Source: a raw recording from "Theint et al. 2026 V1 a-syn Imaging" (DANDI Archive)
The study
Thy1-jRGECO1a mice were injected in primary visual cortex (V1) with alpha-synuclein pre-formed fibrils, which seed aggregates, or a control solution, then imaged awake through a cranial window over the following months. It asks how cortical alpha-synuclein pathology affects spontaneous and visually evoked neuronal activity.

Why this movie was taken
It is one of many recordings, across mice, months, and grating or black-screen sessions. This mouse was awake and head-fixed, 1 month after injection; the file does not say which injection. Two-photon imaging, upper layers of V1. jRGECO1a brightens in neurons and their processes when they fire; it does not report aggregates. Left: fluorescence, fixed contrast. Right: rise above each pixel's 30th percentile in this clip (dF/F), black 0% to white +78%; faint flickering grain is photon noise. By protocol, gratings in one of 8 directions drifted for 1 s, with 3 s of gray between, shown to the opposite eye; onsets and directions are not in the file. Excerpt of 600 of 1500 raw frames (10 Hz), 4 averaged per frame: 0.4 s per frame, 0 to 59.6 s. Pixels 1.1 µm. Rigidly aligned and smoothed; motion in depth remains; bleaching uncorrected. The view may be rotated or mirrored.

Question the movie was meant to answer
Which neurons or processes change in brightness while gratings are shown, when, and how strongly?

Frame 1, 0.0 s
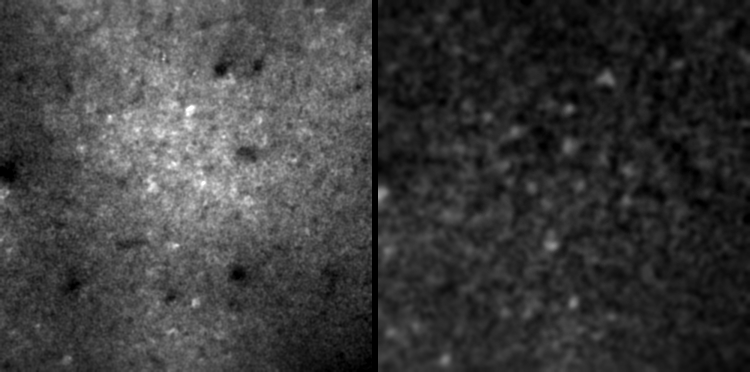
This patch of upper-layer visual cortex opens with few strongly active neurons but a mildly raised diffuse signal. Small, soma-sized spots scattered across the field stand modestly above their own baselines, including one beside the dark vessel at the field's edge, while the tissue between them sits about 10% above its baseline. A single frame cannot tell whether these cells have just fired, are decaying from earlier spikes, or have shifted slightly in depth.

Thy1 drives jRGECO1a mainly in excitatory pyramidal neurons. Spikes open voltage-gated calcium channels, and calcium binding brightens the sensor. In V1 of Thy1-jRGECO1a mice the signal halves within roughly 110 to 180 ms after a response (PMC6181368), so a transient can largely clear between one frame and the next. The diffuse glow between somata is probably densely packed dendrites and axons, the neuropil. The dark round and elongated gaps are probably blood vessels, whose lumen contains no indicator.

In mouse V1, neurons prefer particular orientations or directions but are intermingled, so each grating should recruit a sparse, scattered subset, with changes in arousal or locomotion adding broader activity. The experiment asks whether seeded alpha-synuclein aggregation alters that balance of spontaneous and evoked firing. Because this mouse's injection is unknown and aggregates are unlabelled, nothing here can yet be attributed to pathology.

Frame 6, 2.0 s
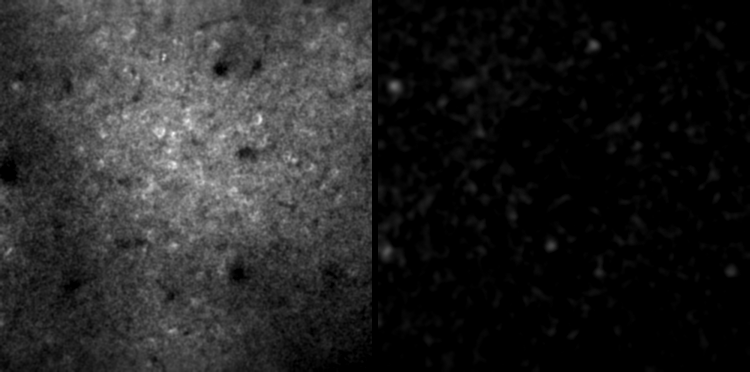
Different neurons fire in turn, each in a short burst. The upper-central neuron that was faintly raised at 0.0 s was on its way up: its calcium peaks at 0.4 s near the top of the dF/F scale, drops clearly by 0.8 s and is almost at baseline by 1.2 s. That fits a brief spike burst followed by calcium clearance and jRGECO1a unbinding.

At 1.6 s a second, scattered set brightens together, including a cell beside a lower vessel that had begun rising by 1.2 s. Some show bright rims around darker centres, as expected when indicator fills the cytoplasm but not the nucleus. A thin, winding streak also appears, probably a dendrite or axon. By 2.0 s most have faded, leaving weak residual signals.

Shared input, from a grating or a change in arousal, could recruit this second group, but stimulus timing is unknown. Diffuse background rises and falls too, possibly neuropil activity or movement in depth.

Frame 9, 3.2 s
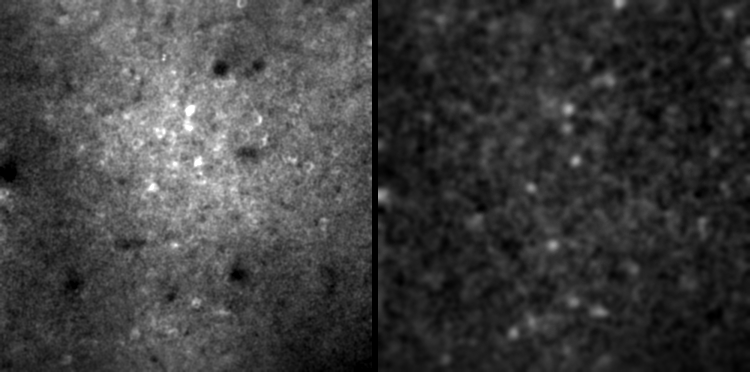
The upper-central neuron that burst at 0.4 s fires again amid close neighbours, and activity then spreads to a wider, scattered set. One neighbour, about 45 µm away, brightens alone at 2.4 s. By 2.8 s it is still raised, while the upper-central neuron reaches the top of the dF/F scale and another cell brightens more weakly. At 3.2 s the neighbour has faded and the upper-central neuron has dropped to roughly half, but the cell just below it, several further down and a few near the lower edge are now up.

The staggered onsets and short lifetimes suggest separate spike bursts. The upper-central neuron's two bursts are only 2.4 s apart, too close for the same phase of successive 4 s grating cycles, so at least one was probably not locked to a grating onset.

The diffuse signal also rises across the field from 2.8 to 3.2 s, which could be neuropil driven by a grating or arousal. Vessel gaps keep their shape and place, so a large movement in depth is unlikely, though a small one could add to the weaker, field-wide rise.

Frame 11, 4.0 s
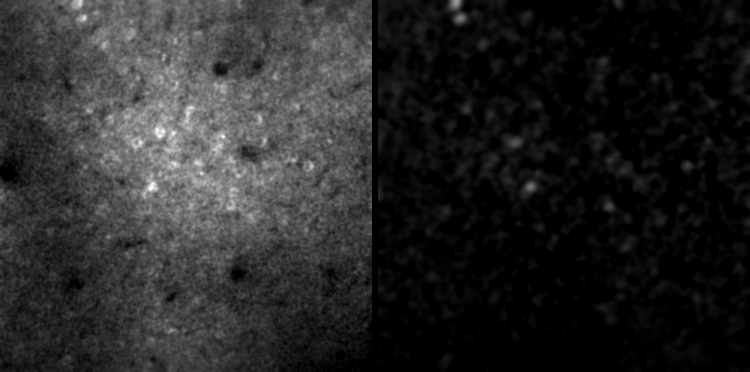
A different subset of neurons fires, then the local network falls nearly silent. At 3.6 s the cells that were active at 3.2 s have mostly faded. A left-central neuron, already modestly raised, surges to the top of the dF/F scale, joined by weaker cells nearby, to its upper left and toward the opposite side, and by a close pair at the upper edge. This turnover fits brief spike bursts passing between intermingled neurons, perhaps with different tuning or input timing.

By 4.0 s the left-central cell retains about two fifths of the scale and most others are near baseline, as calcium is cleared and jRGECO1a releases it. The upper-edge pair stays raised, so those cells probably kept spiking or fired again.

The diffuse signal also falls over two steps, reversing its earlier rise. Neuropil input may be subsiding, as after a grating or an arousal shift. The cells fade on different schedules while vessel gaps stay put, so this looks more like falling activity than the whole plane moving in depth.

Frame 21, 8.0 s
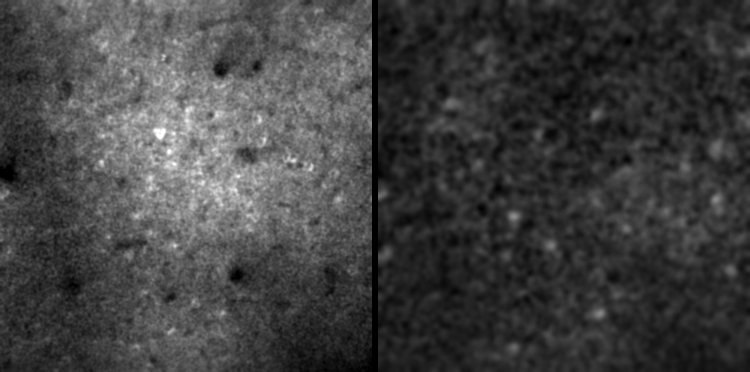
Neurons again take turns firing, with a broad recruitment in the middle of the interval, and some cells burst repeatedly. The upper-central neuron rises weakly at 4.4 s and is already subsiding at 4.8 s, when two neighbours on the side opposite the left-central cell are bright; all three fade by 5.2 s. By 6.0 s a scattered set is active, including the left-central cell, which had fallen close to baseline and so has probably fired again. It peaks near the top of the dF/F scale at 6.4 s together with the upper-central neuron. At 6.8 s the upper-central neuron clips the scale as about ten dispersed cells light up. It drops to about two fifths by 7.2 s, when most others have faded.

This burst came about 4 s after the 2.8 s one, matching the grating cycle, but the weaker 4.4 s rise between them does not fit, and one repeat cannot establish visual driving.

A bright central soma fills in moderately at 7.6 and 8.0 s as its calcium rises. At 8.0 s diffuse signal rises to about 12% above baseline while somata are only weakly raised, so neuropil input is probably active without much local firing.

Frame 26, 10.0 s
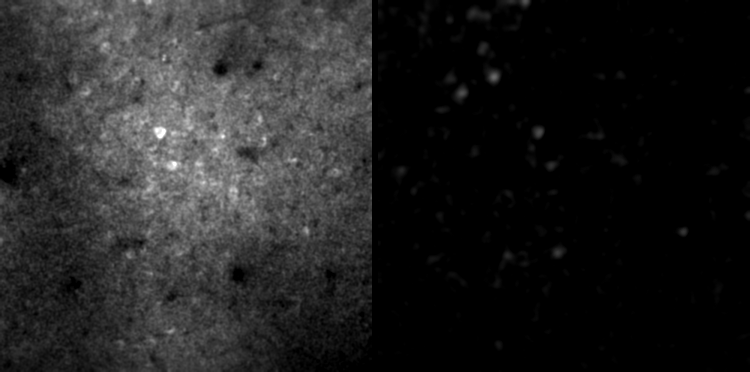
The central soma, the brightest cell in the field even at rest, fires a strong burst at 9.6 s with a small local group. At 8.8 s its calcium is back at baseline, leaving only a rim around a dark nucleus. It rises at 9.2 s and reaches the top of the dF/F scale at 9.6 s, when the whole soma looks filled. The cell keeps the same shape and place throughout, and neighbouring structures do not change, so this is probably calcium rising and clearing rather than the cell leaving the imaging plane. Bright cytoplasm above and below the nucleus probably blurs over it at the peak. Several nearby somata or processes brighten with it, more weakly.

By 10.0 s the central soma falls to about a third of the scale, while several cells in the upper left become modestly raised.

The diffuse signal, still raised through 9.2 s, halves by 9.6 s and collapses nearly field-wide by 10.0 s, probably as neuropil activity subsides. It falls while the central soma peaks, so the two are partly independent. The peak comes only 2.8 s after the 6.8 s burst, so it does not extend the 4 s rhythm and may be spontaneous.

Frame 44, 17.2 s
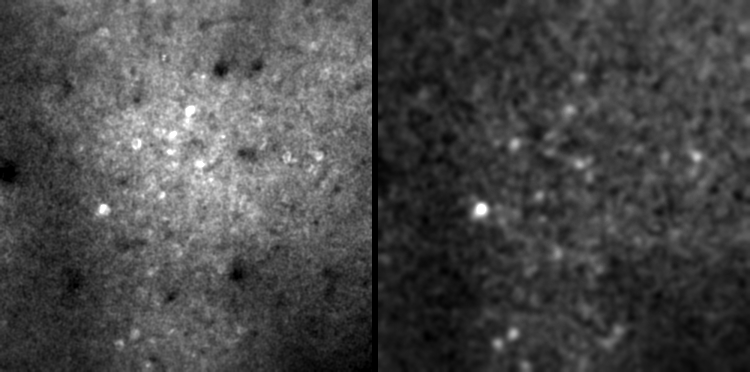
Neurons keep firing in small, changing subsets, and at least one newly active cell bursts twice. The upper-central neuron is modestly raised at 11.2 s and falls back. At 12.0 s the left-central neuron of 3.6 and 6.4 s reaches the top of the dF/F scale. At 12.4 s that cell has largely faded and the upper-central neuron is at the top, alongside a weaker adjacent cell and a near-maximal soma beside a lower vessel. These are near baseline by 13.6 s, when a different neuron, further out on the left and about 60 µm from the left-central one, is strongly raised almost alone. It is silent again by 14.4 s. Three other somata dominate at 14.8 s, and the left-central neuron returns moderately at 16.0 s. At 17.2 s the outer-left cell is again at the top of the scale.

Its two bright phases, 3.6 s apart, roughly match the grating cycle, but different directions should drive a tuned cell unequally, so arousal or spontaneous bursting remains possible.

Diffuse signal is near baseline at 13.6 and 16.8 s, then rises to about 16% field-wide at 17.2 s, suggesting a surge of neuropil activity. The central soma is only a baseline rim for most of this time.

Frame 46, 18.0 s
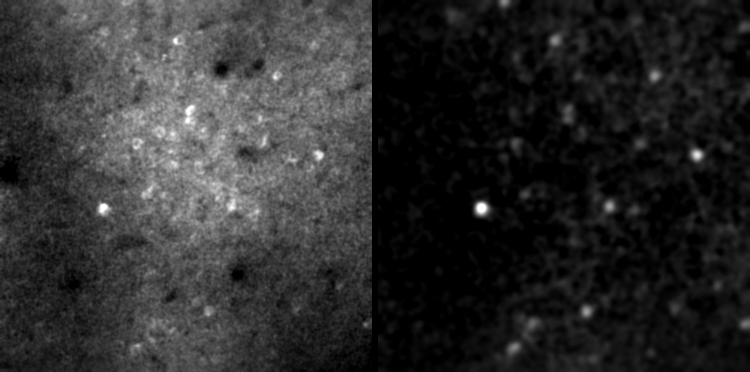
The outer-left neuron keeps its calcium high while a new, scattered set of neurons joins it. It stays at the top of the dF/F scale through 18.0 s. Calcium signals in these mice halve in under 0.2 s once firing stops, so it almost certainly continued spiking for at least most of this time. Although this scale clips, its fluorescence peaks at 17.6 s, at least about 110% above its own baseline, and is only slightly lower at 18.0 s.

On the opposite side, a neuron already raised at 17.2 s surges to the top at 17.6 s and is slightly weaker by 18.0 s. Two close neighbours below centre appear at 17.6 s; one persists while the other fades. A cell beyond the upper vessels strengthens, and several near the lower edge are up at 18.0 s.

Diffuse signal falls in two steps, from about 16% to 3% above baseline, even as these somata brighten. Neuropil input is probably subsiding while a few neurons still fire, so local spiking and the field-wide signal are at least partly separate. Vessel gaps keep their outlines, so movement in depth is unlikely to explain the opposite changes.

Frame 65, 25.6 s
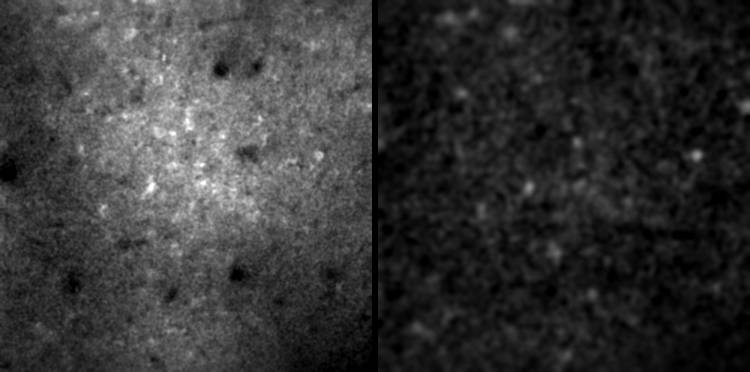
The upper-central neuron dominates, firing in several separate bursts between lulls. At 18.8 s a broad set of more than ten neurons, mainly central and on the opposite side, is moderately raised; by 19.2 s the whole field is silent. At 20.0 s the upper-central neuron reaches the top of the dF/F scale with a neighbour about 35 µm away, the left-central region and several others, on a raised diffuse signal. At 20.4 s it stays high almost alone, and at 20.8 s it is near baseline. It rises again, moderately, at 21.2 to 21.6 s, just before the left-central neuron fires strongly at 22.0 s.

At 23.6 s the upper-central neuron is back at the top together with a neuron at the top edge. The edge cell stays clipped at 24.0 s as the upper-central neuron dips to about half, then the upper-central neuron peaks again at 24.4 s. Both, and the rest of the field, are quiet at 24.8 and 25.2 s.

Onsets at 20.0, 21.2 and 23.6 s do not keep one 4 s phase, so visual driving stays unproven. At 25.6 s the opposite-side neuron active at 18.0 s is modestly raised again over a diffuse signal that is probably neuropil.

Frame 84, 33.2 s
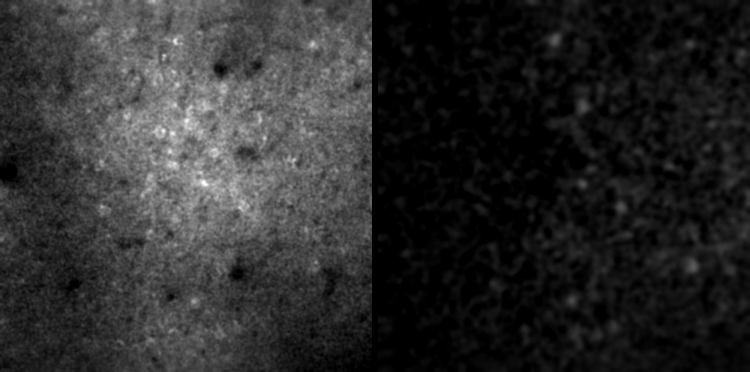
Neurons keep firing in sparse, rapidly changing groups, broken by two near-complete silences. At 26.8 s a neuron between the centre and the opposite-side cell active at 25.6 s is raised almost alone, and at 27.2 s the field reaches its dimmest moment so far. At 27.6 s that neuron fires again with the outer-left neuron of 13.6 and 17.2 s; by 28.0 s its rim is visible but its calcium is back at baseline.

The outer-left neuron stays at the top of the dF/F scale from 27.6 to 28.4 s, another sustained burst, joined at 28.0 s by two dispersed neurons. The central soma rises at 29.2 s. At 29.6 s a neuron about 27 µm from the now quiet outer-left cell is raised beside a thin streak, probably a neurite. A neuron about 20 µm below the upper-central cell is at the top at 30.0 and 30.4 s; at 31.2 s the outer-left cell fires again as diffuse signal surges; at 31.6 to 32.0 s the upper-central neuron takes over.

This turnover fits intermingled tuning or spontaneous firing; nothing shows that one neuron drives the next. The field is silent again at 32.8 s, and by 33.2 s only weak somatic signals have returned.

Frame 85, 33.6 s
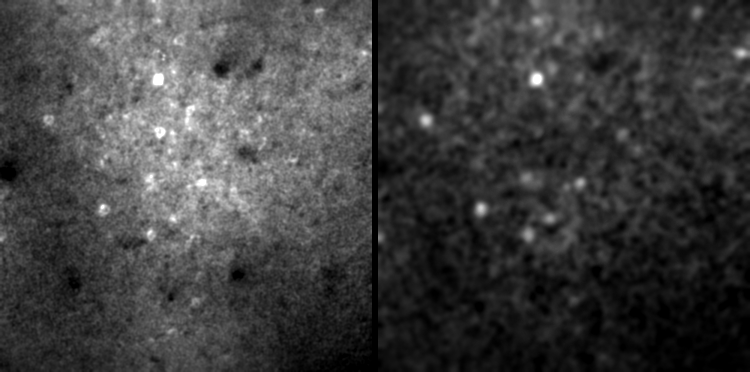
The quiet network abruptly recruits a scattered set of neurons. A neuron in the upper tissue, about 50 µm from the upper-central cell and not strongly active before, jumps from near baseline to the top of the dF/F scale within 0.4 s. Its whole soma is bright, which fits a strong spike burst. Two neurons toward the left side rise strongly with it, one of them the outer-left cell that fired at 31.2 s. A cell near the opposite edge also rises, several central somata rise more weakly, and the upper-central neuron itself stays modest.

Such near-synchrony suggests shared input, from a grating or an arousal shift. Scattered sets also appeared at 1.6 and 17.6 s, each a multiple of 4 s earlier, but many other bursts do not fit that phase, so visual driving stays unproven.

Diffuse signal rises across the field, most in the upper and left tissue, probably from neuropil activity. The central soma sharpens into a rim without a dF/F rise beyond that of the tissue around it, so not every brighter-looking cell here has fired.

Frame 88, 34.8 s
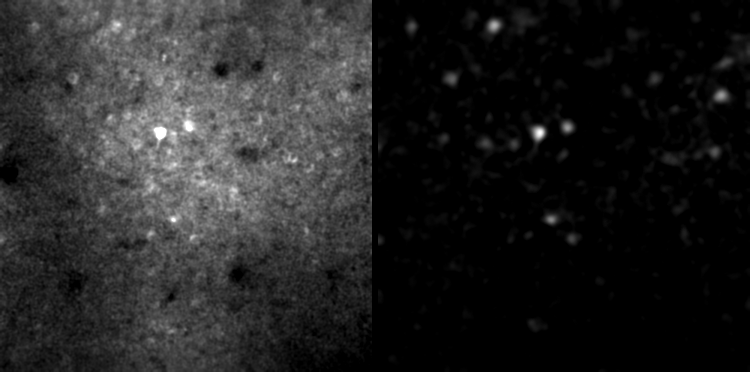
The first group of neurons falls silent and a different set takes over. The upper neuron drops from the top of the dF/F scale to about two fifths by 34.0 s and is near baseline by 34.4 to 34.8 s, as are most of its companions, consistent with a short shared burst followed by calcium clearance.

The central soma that was a rim at 33.6 s then fills in, strongly raised at 34.4 s and near the top of the scale by 34.8 s, with a thin process, probably a proximal dendrite, leaving the soma. The neuron that fired at 30.0 to 30.4 s, about 30 µm to one side, brightens with it, while a neighbour on the other side, raised at 34.4 s, has faded. Cells near the upper edge and on the opposite side also rise.

Diffuse signal meanwhile collapses to or below baseline, so these somata brighten against the trend of the tissue around them. That argues for real firing rather than a field-wide brightness change. The process becomes clear when the soma is brightest, as expected if calcium rises in the dendrite too, although a slight depth shift could help reveal it.

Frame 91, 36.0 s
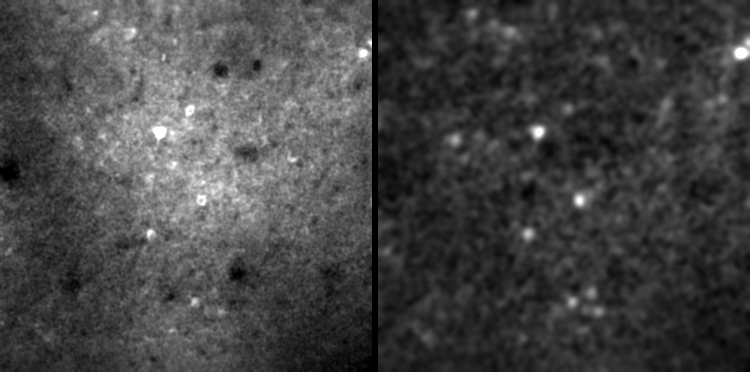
The network falls almost silent, then a partly new set of neurons activates together. By 35.2 s the central soma drops from the top of the dF/F scale to a near-baseline rim, and its companions fade. At 35.6 s almost the whole field is at or below baseline.

At 36.0 s the central soma fills again to the top of the scale, with its proximal process back in view. Its rim was visible in the same place and shape throughout the silence, so it probably fired a second burst rather than leaving and re-entering the plane. Its bright neighbour of 34.8 s does not reappear, while a neuron further down and one at the opposite edge surge to or near the top of the scale. The edge cell roughly doubles its fluorescence. Weaker cells join below.

Diffuse signal rises field-wide, from below baseline to about 13% above it, within 0.4 s, probably reflecting shared neuropil input. Coming 2.4 s after the 33.6 s burst, this recruitment cannot be the same phase of the next grating, leaving spontaneous or arousal-linked firing possible.

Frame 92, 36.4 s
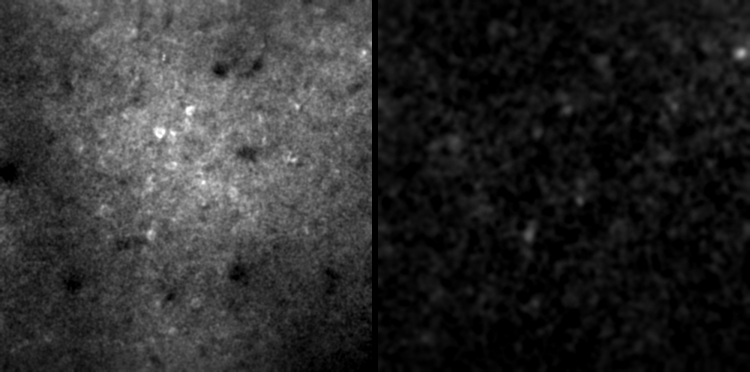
The recruited group falls silent almost as fast as it appeared, much like the collapse between 34.8 and 35.2 s. The central soma keeps about a fifth of its rise above the surrounding tissue, again a rim around a dark nucleus with its proximal process gone. The neuron further down merges into the background, and the weaker cells below fade. The opposite-edge neuron alone stays clearly raised, at more than half the scale, so it probably had a larger transient or kept spiking. A lower-central cell keeps a weak residual.

The spikes have probably stopped and calcium is being cleared. In V1 of Thy1-jRGECO1a mice the signal halves in roughly 110 to 180 ms (PMC6181368), so losing most of a transient within 0.4 s needs nothing more than clearance.

Diffuse signal also falls field-wide, to about 3% above baseline, probably as neuropil activity subsides. Vessel gaps and somatic rims hold their places, so movement in depth is not needed to explain this silence, though a small shift cannot be ruled out.

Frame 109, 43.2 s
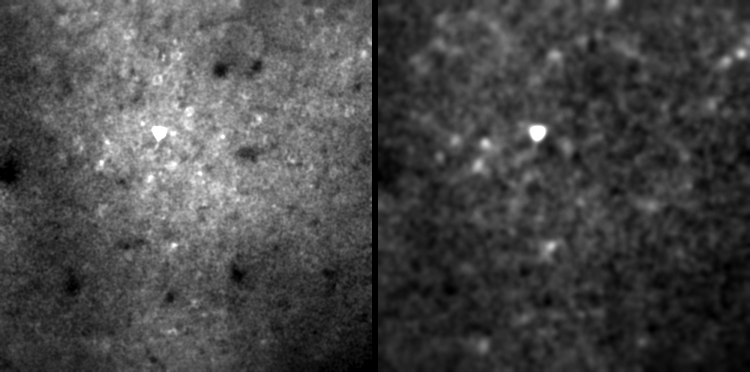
The central soma fires a long burst and then another strong one, while its companions change. At 36.8 s the upper neuron of 33.6 s reaches the top of the dF/F scale again, with the central soma moderately raised, and at 37.6 s the field is silent. The central soma is then strongly raised from 38.0 through 39.6 s, so it must have kept spiking for well over a second. At 38.8 s a neuron near the opposite edge and one at the lower edge join it. A top-edge cell fires at 39.2 s, and by 39.6 s two other upper-edge neurons are up as the central soma begins its decline to a weak rim at 40.0 s.

From 42.0 to 42.8 s the central soma is a baseline rim, still in its usual place. At 43.2 s it jumps back to the top with its proximal process visible, alongside a close pair to its left, a neuron above a lower vessel and a pair at the opposite edge.

The onsets at 38.0 and 43.2 s are 5.2 s apart, and the first burst outlasts a 1 s grating, so neither fits a simple grating response. Diffuse signal peaks at 38.8 and 43.2 s, probably neuropil active with the local group.

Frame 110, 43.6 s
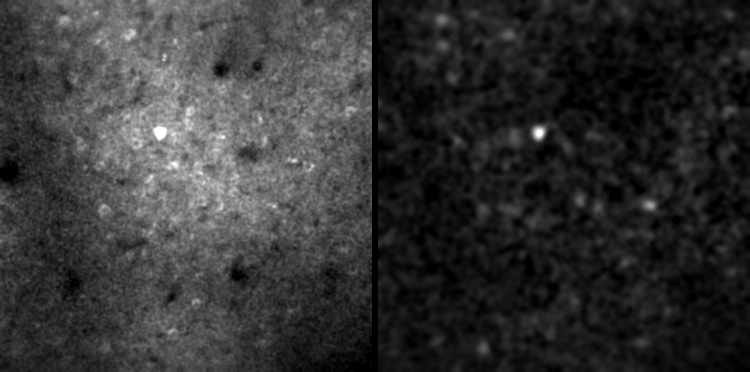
The central soma keeps its calcium high while most of its companions fall silent. It is still near the top of the dF/F scale, though its bright area is smaller and rounder and its proximal process has faded. In the similar collapses at 35.2 and 36.4 s it dropped to a near-baseline rim within 0.4 s. Staying bright this time, as the tissue around it dims, points to a larger or longer spike burst, since calcium signals in these mice halve in under 0.2 s once firing stops. Clipping at 43.2 s hides how far its calcium has already fallen.

The close pair to its left, the neuron above the lower vessel and the opposite-edge pair are nearly at baseline. A neuron toward the opposite side, faint at 43.2 s, is now clearly raised, with two weaker cells nearer the centre, so a few neurons probably began firing later.

Diffuse signal falls field-wide by more than half, probably as neuropil activity subsides. Cells that fade, persist and newly appear are intermingled, which a shift of the whole plane would not readily produce.

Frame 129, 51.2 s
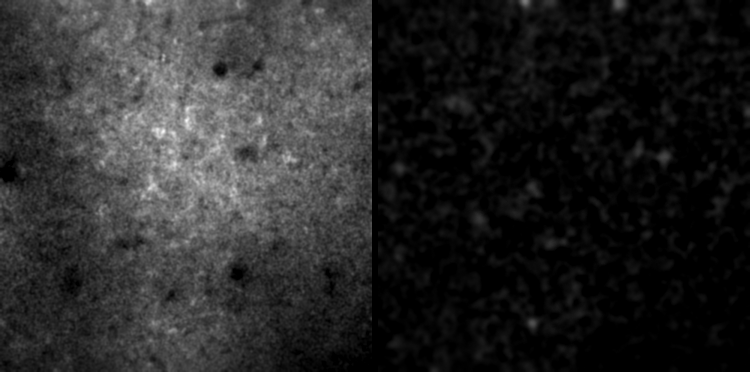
The central soma's long burst ends, and different small sets of neurons then take turns firing between lulls. Still high at 44.0 s, this soma is weakly raised in an almost silent field by 44.8 s. At 46.0 s about ten other neurons stand out, mainly in the upper and left tissue and including a close neighbour, while the central soma stays a baseline rim. Such selective recruitment fits real spiking better than a shift of the whole plane.

At 46.8 and 47.2 s nearly everything is below baseline, although many rims remain crisp. The field is no dimmer than in earlier lulls, so low neuropil activity explains this without bleaching. Diffuse signal returns at 47.6 s, and the central soma refills moderately at 48.8 s with a few scattered cells. At 49.6 s the left-central neuron reaches the top of the dF/F scale almost alone, against tissue at baseline. It stays bright at 50.0 and 50.4 s and is about half raised at 50.8 s, so it probably kept spiking for a second or so. A top-edge neuron joins it at 50.4 s. At 51.2 s only two upper-edge cells stand out.

The central soma's moderate return 5.6 s after the 43.2 s peak again does not fit the 4 s grating cycle.

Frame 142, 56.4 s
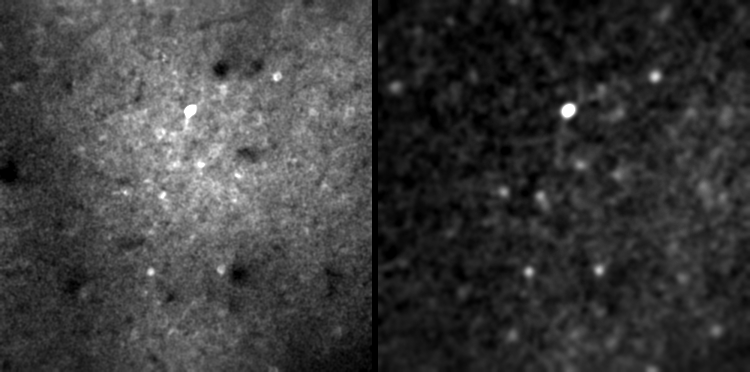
The upper-central neuron becomes the dominant cell, with raised calcium that outlasts its earlier bursts. At 52.0 s the central soma leads, at the top of the dF/F scale with a small neighbour and a neuron at the opposite edge, while the upper-central neuron is only moderately raised. It keeps that level to 52.8 s, longer than the central soma, and both are near baseline by 53.6 s. It then climbs through 54.0 and 54.4 s and sits at the top at every frame from 54.8 to 56.4 s. Signals in these mice halve in under 0.2 s, so it probably kept spiking for about two seconds. Its brightness survives low diffuse signal at 55.6 s, which argues against movement in depth as the main cause.

Its companions change meanwhile. A lower-left neuron stays raised from 54.4 s; another cell further down appears at 54.8 s and again at 55.6 s; an opposite-side neuron is bright at 55.6 and 56.0 s and has faded by 56.4 s, when one beside a lower vessel and several others join.

Its proximal process, probably a dendrite, is clear at 56.4 s as diffuse signal rises, mainly on the opposite side; dendritic calcium or neuropil activity could contribute. This phase outlasts one 1 s grating, so arousal or spontaneous bursting must be considered alongside visual drive.

